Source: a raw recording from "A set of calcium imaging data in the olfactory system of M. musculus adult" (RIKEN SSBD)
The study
In vivo two-photon GCaMP imaging of the adult mouse olfactory system, from sensory neurons and their axon terminals to mitral/tufted cells. Activity is compared during nasal airflow (natural breathing, artificial sniffing or continuous flow) and during odors at several dilutions.

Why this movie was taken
It is one of many odor trials, not chosen for what it shows, and may be uneventful. A tracheotomized mouse receives artificial sniffs, one per 0.6 s (inferred), and octylamine 1:100 (name and dilution inferred from a file label) for 12 s. Stimulus times are not recorded; onset near 55 s is inferred from signal timing in sampled trials of the series. GCaMP3 is in mitral/tufted cells, probably dendrites in glomeruli (inferred). Both panels show the same 509 x 24 µm strip, 0.66 µm per displayed pixel. Top: fluorescence, gray, lightly smoothed. Bottom: dF/F against the 48-53 s mean, with 4 µm blur: black no change, red +30%, yellow +80%, white +150% or more, blue -25%, cyan -50%. Each of 264 frames averages 3 scans, 0.106 s apart, covering 48.0-75.9 s of an 81 s recording. Detector offset is not subtracted; motion and bleaching are not corrected. The narrow strip limits what can be identified.

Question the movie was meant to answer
Does mitral/tufted calcium signal change around the odor exposure or with the sniff cycle, and if so where, when and in which direction?

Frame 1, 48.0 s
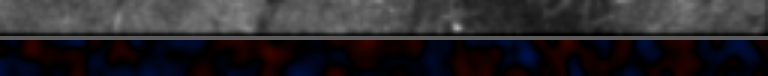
Mitral and tufted cells, the output neurons of the olfactory bulb, are near their resting calcium level here, before the inferred odor onset. Each typically sends one apical dendrite into a glomerulus, where sensory axons expressing a single odorant receptor release glutamate onto its tuft. Depolarization and spiking admit calcium, which GCaMP3 reports as brighter fluorescence, while periglomerular and other interneurons can inhibit the tufts and lower it. The strip shows fairly even, finely textured fluorescence, as expected of densely packed labelled dendrites, broken by a dimmer stretch right of centre that thin processes cross, with one compact bright spot at its edge. That stretch is probably a gap between glomeruli or tissue shaded by a surface vessel; the strip is too narrow to outline a glomerulus or identify the spot.

Sniffs drive air over the epithelium every 0.6 s or so, and in other work airflow alone can pace these cells. Octylamine, an amine, should recruit only glomeruli whose receptors bind it, so excitation or suppression could be local. For now, small rises and falls are scattered along the strip without following its structure, which fits noise around baseline better than a coordinated response. One frame cannot reveal sniff locking.

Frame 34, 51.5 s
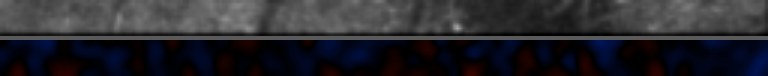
The mitral and tufted dendrites stay near resting calcium through these 3.5 s, with no sustained excitation or suppression, but those at the far right pulse faintly and regularly. GCaMP3 there rises and falls by about 4% from trough to peak roughly every 0.6 s, the inferred sniff period. The rhythm weakens toward the dim stretch and is absent on the left. The weak dips and rises that seem to sweep much of the strip around 49-50 s are partly this pulse, with noise on top.

The compact bright spot and the thin processes keep their places. The tissue does shift by a fraction of a micrometre, but at about 2 Hz, perhaps with the animal's own breathing through the trachea, so movement does not explain a pulse at 1.67 Hz.

This quiet fits a period before odor, with airflow already pacing one group. In other work, rhythmic air movement drives olfactory sensory neurons even without odor, partly through mechanosensation, and many mitral and tufted cells follow it (PMC7378796). Residual odor in the air stream could act the same way.

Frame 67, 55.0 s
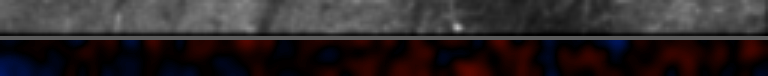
The mitral and tufted dendrites are still close to resting calcium as the inferred odor onset arrives, with no clear odor response yet. The far-right group keeps its small pulse of about 2-3% above and below rest once per sniff, peaking near 54.3 and 54.9 s. The weak GCaMP3 rises at 54.4 and 55.0 s, about 3% at the far right, therefore fall at the top of its ordinary cycle. A similarly faint rise at 52.0 s, gone by 52.7 s, also followed a peak of this cycle, although it spread to the left end, which does not pulse.

The rises also reach the middle of the strip, where the part beside the compact bright spot is up about 3%, within twice its resting flicker. Airflow pacing is the simplest reading at the far right; noise or the first calcium entry after odor could contribute in the middle. If octylamine has begun to recruit these cells, the rise should outlast a sniff cycle and grow, since odor must first reach the epithelium and GCaMP3 reports calcium with a lag.

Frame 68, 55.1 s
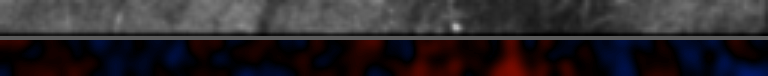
A few mitral and tufted dendrites in the middle of the strip may be starting to take up calcium over this tenth of a second, while the far right swings the other way. Within the dim stretch GCaMP3 reaches about 15% above baseline at its strongest point, and that patch averages about 6%, some three times its resting flicker. The part beside the compact bright spot is up about 4%. Neither rise yet brightens the thin processes clearly, so noise remains possible until it persists.

Right of the dim stretch the weak rise of 55.0 s breaks up and the far-right signal falls from about 3% above to 2% below baseline. That fits the falling side of its small sniff-paced pulse, which last peaked near 54.9 s, so the group is probably following airflow rather than entering inhibition. The far left only flickers. A rise confined to the middle, as the airflow-paced group declines, is what local odor drive would look like at its start.

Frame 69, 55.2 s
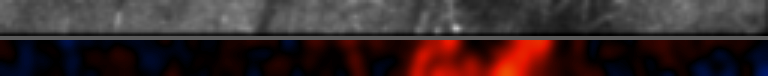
A restricted group of mitral/tufted dendrites is now taking up calcium, the first convincing excitation in this trial. Within a tenth of a second, GCaMP3 rises to roughly 20-40% above baseline in two patches, one beside the compact bright spot and one slanting across the dim stretch. Puncta and fine processes beside the spot also brighten in the fluorescence itself, while the rest of the strip only flickers. The structures hold their places and no matching losses flank the gains, so movement is an unlikely explanation.

Both patches were faintly raised at 55.1 s, so this is that response gathering strength. Such local timing fits octylamine driving receptor-specific sensory input, and spiking and glutamate-driven depolarization probably open calcium channels in the tufts. The patches together span about 90 µm, compatible with parts of one glomerulus or two small neighbours. A single airflow-driven burst remains possible until later sniffs are seen.

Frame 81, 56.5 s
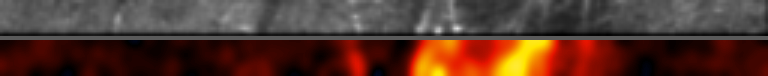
The recruited mitral/tufted dendrites keep taking up calcium, and they do so in steps paced by the sniffs. GCaMP3 climbs steeply by 55.4 s, then peaks at 55.4, 56.0 and 56.5 s, about one sniff apart, in the slanting patch. Between peaks it loses some 8-9 points, several times its resting flicker, before each new peak goes higher. Each sniff probably brings a fresh volley of odor-driven input that adds calcium faster than it is cleared. The strongest parts reach about 80% beside the compact bright spot and 90% in the slanting patch. Three successive volleys make a single airflow burst less likely. The patches now join along one side around a less active pocket, so they may belong to one unevenly driven glomerulus, though blur could bridge two neighbours.

Weaker excitation also persists along two narrow bands flanking the main zone, matching a beaded process on one side and thin processes on the other. These are probably dendrites of responding cells or sparsely driven neighbours. The extreme left rises about 6% from 55.6 s and much of the remaining strip is faintly raised by 56.5 s, perhaps from weak shared activity or out-of-focus fluorescence. No sustained suppression appears.

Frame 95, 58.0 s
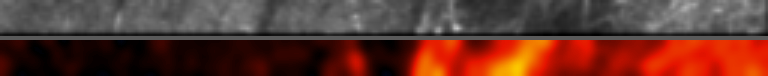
A second group of mitral/tufted dendrites is now being recruited at the far right, about 1.5 s after the first. GCaMP3 there is near baseline at 56.5 s, 11-16% up by 56.7-57.0 s, and about 35% up by 58.0 s over some 80 µm reaching the strip's end. The fluorescence texture itself brightens in place, so tissue movement is an unlikely cause. This is probably a separate glomerulus whose receptors bind octylamine less strongly, or one held back at first by inhibition.

Its rise comes in steps: a peak at 57.4 s, a partial fall at 57.8 s and a higher peak at 58.0 s. This same group already pulsed every 0.6 s before odor, so the steps are probably odor drive added to its sniff-paced input.

The first group stays sniff-paced, with peaks near 57.1 and 57.9 s, but each is lower than at 56.5 s, perhaps through receptor adaptation or growing periglomerular inhibition. The faint rise at the left roughly halves to about 3%, too weak to call lasting recruitment.

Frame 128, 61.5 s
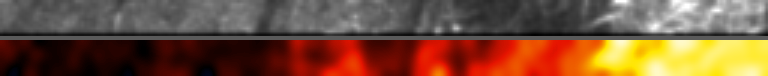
The far-right mitral/tufted dendrites have become the dominant responders while the first group weakens, so odor is driving the two populations on different schedules. GCaMP3 at the far right climbs from about 35% to 70% by 59.7 s, steepest between 59 and 60.5 s, and slows only from about 61 s, with the zone averaging just over 100% by 61.5 s. Branching processes bordering the dim stretch brighten in place as the active zone widens to about 110 µm, probably one glomerulus filling in. Such a strong response makes my earlier suggestion of weak octylamine binding less convincing; slow odor build-up, delayed release from inhibition or recurrent glomerular excitation could explain the late climb.

The first group's slanting patch falls from roughly 70% to 45% at its strongest, compatible with receptor adaptation or inhibition, perhaps recruited by its neighbour. It still pulses with each sniff, and the far right pulses too, about 0.15 s later. A third zone, around the beaded process, spreads from about 60 s to some 70 µm at 15-20%, with the process itself near 30%. The far left stays within a few percent of baseline.

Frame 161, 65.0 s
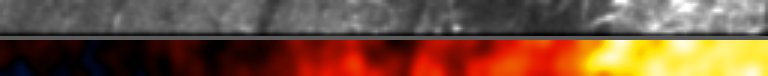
The odor-driven mitral/tufted populations settle into a sustained state. At the far right, the steep recruitment ends by about 62 s: GCaMP3 then holds near 105-115%, with the same branching dendrites and neuropil staying bright and a slight gain at the inner border. Calcium entry now roughly balances extrusion and buffering, so sensory input and local excitation are probably still strong, though a sensor nearing saturation could hide further increases.

The first group's slanting patch also stops declining and holds near 35-40% on average, while the part beside the compact bright spot slips toward 20-25%. This fits partial adaptation or inhibition reaching a steady level, rather than withdrawal of odor. The third zone averages 20-25%, highest at the beaded process, near 38% around 62-63 s.

All three zones ride on the sniff rhythm at different phases. Within the 0.6 s cycle the third zone peaks first, the slanting patch about 0.15 s later and the far right another 0.15 s later. In other work tufted and mitral cells prefer different sniff phases (PMC7378796), so cell type, receptor latency or inhibition could set these lags. The left end remains near baseline.

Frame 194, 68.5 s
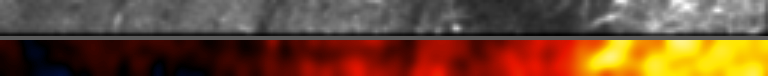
The mitral/tufted populations begin to lose their odor-driven excitation together, after holding a plateau until about 66.7 s. The third zone drops within a few tenths of a second from about 23% to 17%, and the first group's slanting patch goes from about 40% to 30% by 67.3 s, with the part beside the compact bright spot falling too. The far right slips only from about 100% to 93% over the same 0.6 s, then falls steeply to about 78% by 67.9 s, with little further loss by 68.5 s. Its branching dendrites at the inner border stay the most active, and all structures keep their places.

A near-synchronous decline after a long plateau suggests a shared cause, probably odor ending. Twelve seconds after the first calcium rise near 55.2 s would be 67.2 s, in the middle of this fall, whereas separate adaptation in each glomerulus need not coincide. The later steep fall at the far right could reflect sensor saturation masking early calcium loss, recurrent excitation or slower loss of odor there. Its high remaining signal probably combines slow clearance with lingering odor or continued firing. The left end stays near baseline, without consistent suppression.

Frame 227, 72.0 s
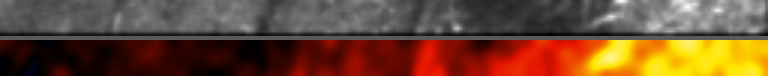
The mitral/tufted populations stop losing excitation and settle onto a second, lower plateau. The far-right dendrites stay roughly 60-100% above baseline for these 3.5 s, averaging about 80%, with the same branching processes bright and no net decay. GCaMP3 should dim substantially over that time if calcium entry had stopped, so slow clearance, which I offered for the remaining signal, is now unlikely to explain it. Continued firing is more probable, driven by lingering odor, recurrent glomerular excitation or odor that has not fully ended; the inferred 67 s offset is therefore less secure.

The sniff rhythm supports continued firing. The far right and the third zone still rise and fall by about 4-5 points every 0.6 s, which needs fresh calcium entry on each cycle. The slanting patch, by contrast, holds near 25% with no clear rhythm left, and the third zone averages about 15%. Beside the compact bright spot, GCaMP3 dips to about 20-25% by 69.6 s, then recovers to 30-35% along a narrow slanting band. This could be renewed activity in a few dendrites, but the band fluctuates and borders a dark line, so slight movement could contribute. The left end stays near baseline.

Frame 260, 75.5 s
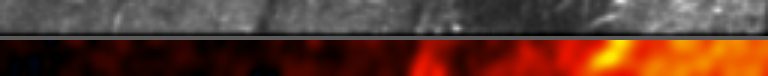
The mitral/tufted populations resume losing excitation, so the second plateau was a pause in a slow, uneven return toward rest. At the far right, GCaMP3 steps down from roughly 80% above baseline to 63% by 72.6 s, then keeps declining in sniff-paced swings to about 50% by 75.5 s. The first step coincides with a brief dip at the far left, so a shared fluctuation or slight focus change may exaggerate it, but the far right does not recover as the left does.

The branching dendrites at the inner border also fade, from about 110% to 80% in their brightest parts, yet remain the most active. The first group's slanting patch slips to about 20%, and the third zone nears baseline at about 5%, still faintly pulsed. The brightest part of the band beside the compact bright spot persists near 30% with structures in place, making movement a less likely cause.

This decline outlasts GCaMP3's usual decay, and the continuing 0.6 s swings show that airflow still drives calcium entry. Firing is probably waning gradually as residual odor or recurrent excitation fades. No lasting suppression follows.

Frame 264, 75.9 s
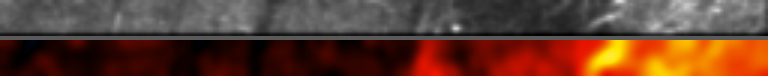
The mitral/tufted populations do not visibly change over these last 0.4 s, so the movie ends with the odor response waning but unfinished. Far-right dendrites stay about 50% above baseline, and the brightest branching processes at their inner border stay above 80%. GCaMP3 in the band beside the compact bright spot dips at 75.8 s and returns by 75.9 s, and a small rise just left of it lasts only about 0.3 s; neither exceeds the flicker.

Across the trial, calcium rose locally from about 55.1 s, first in the group around the compact bright spot and dim stretch, later at the far right, then declined unevenly from about 67 s. The left end never rose by more than a few percent, which argues against a general drift in brightness and favors receptor-specific odor drive. Residual odor or recurrent excitation probably sustains the remaining calcium. No lasting suppression appeared. This interval is shorter than one sniff and adds nothing on pacing by itself, but the 0.6 s rhythm ran at the far right before odor and in each responding zone during it.

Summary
Mitral and tufted dendrites receive glutamate from sensory axons within glomeruli, each serving one receptor type, while local interneurons restrain them. GCaMP3 reports the resulting calcium entry. From 48 to 55 s the dendrites stayed near rest, except for a pulse of about 4% at the far right once per sniff. From about 55.1 s, a group around the compact bright spot and the dim stretch took up calcium in sniff-paced steps, reaching 80-90% above baseline at its strongest within about two sniffs. A far-right group joined at 56.7-57.0 s and climbed to just over 100% by 61.5 s, while the first group's slanting patch eased to about 40%. A third zone, around the beaded process, spread from about 60 s to 20-25%.

This pattern stayed nearly steady until about 66.7 s. Excitation then fell in all three zones by 68 s, held on a lower plateau until 72 s in the far-right group, and waned slowly. By 75.9 s that group was still about 50% above baseline. The left end never rose by more than a few percent, favoring local, probably receptor-specific drive over general drift.

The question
Yes to both parts. Around the odor, calcium increases in restricted zones: absent at 48.0 s, emerging at 55.1-55.2 s, strong in the first group at 58.0 s, dominant at the far right from 61.5 s, declining by 68.5 s and unfinished at 75.9 s. No lasting suppression appeared. Three other octylamine trials of the same strip repeat this sequence, with first-group onset at 55.3-55.5 s. Stimulus times are inferred and no odor-free trial was compared, so octylamine as the cause is likely but not proven.

For the sniff cycle, signal rises and falls every 0.6 s. The rhythm is present at the far right before, during and after the odor, in the first group mainly during it, and in the third zone from its recruitment to the end. It is absent or very weak at the left. The tissue sways mainly near 2 Hz, a different rhythm, so movement is an unlikely source. Without a recorded sniff signal, the phase relative to inhalation is unknown.

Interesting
1. The zones peak at different sniff phases. In the plateau, the third zone leads, the slanting patch follows by about 0.15 s and the far right by about 0.15 s more; the other trials give similar lags, though the third zone's rhythm is weak in one. Receptor latency, the mix of tufted and mitral dendrites (which prefer different phases in other work, PMC7378796) or inhibition could set this. Recording nasal pressure while imaging sensory axons in the same glomeruli would separate input timing from bulb circuitry.

2. The far-right dendrites follow airflow before odor, yet join the odor response about 1.5 s late. In the other trials they start about 1.6-3.8 s after the first group. Slow odor build-up, release from inhibition or recurrent excitation could explain it. They reach the highest fractional signal, but the unsubtracted detector offset probably shrinks responses most in the dim stretch, so that ranking is less secure than the order. Several dilutions and local GABA receptor block would test this.

3. Far-right calcium fell near 67 s, about 12 s after onset, then held for 4 s longer than GCaMP3 decay should allow while still pulsing with the sniffs. Continued sniff-driven input is therefore likely, but residual odor and recurrent excitation are not separated. A photoionization detector at the nostril, alongside mitral/tufted spikes, would test this. The branching dendrites at the inner border faded too, keeping nearly 60% of their plateau signal against nearly 50% for their neighbours, a modest difference.

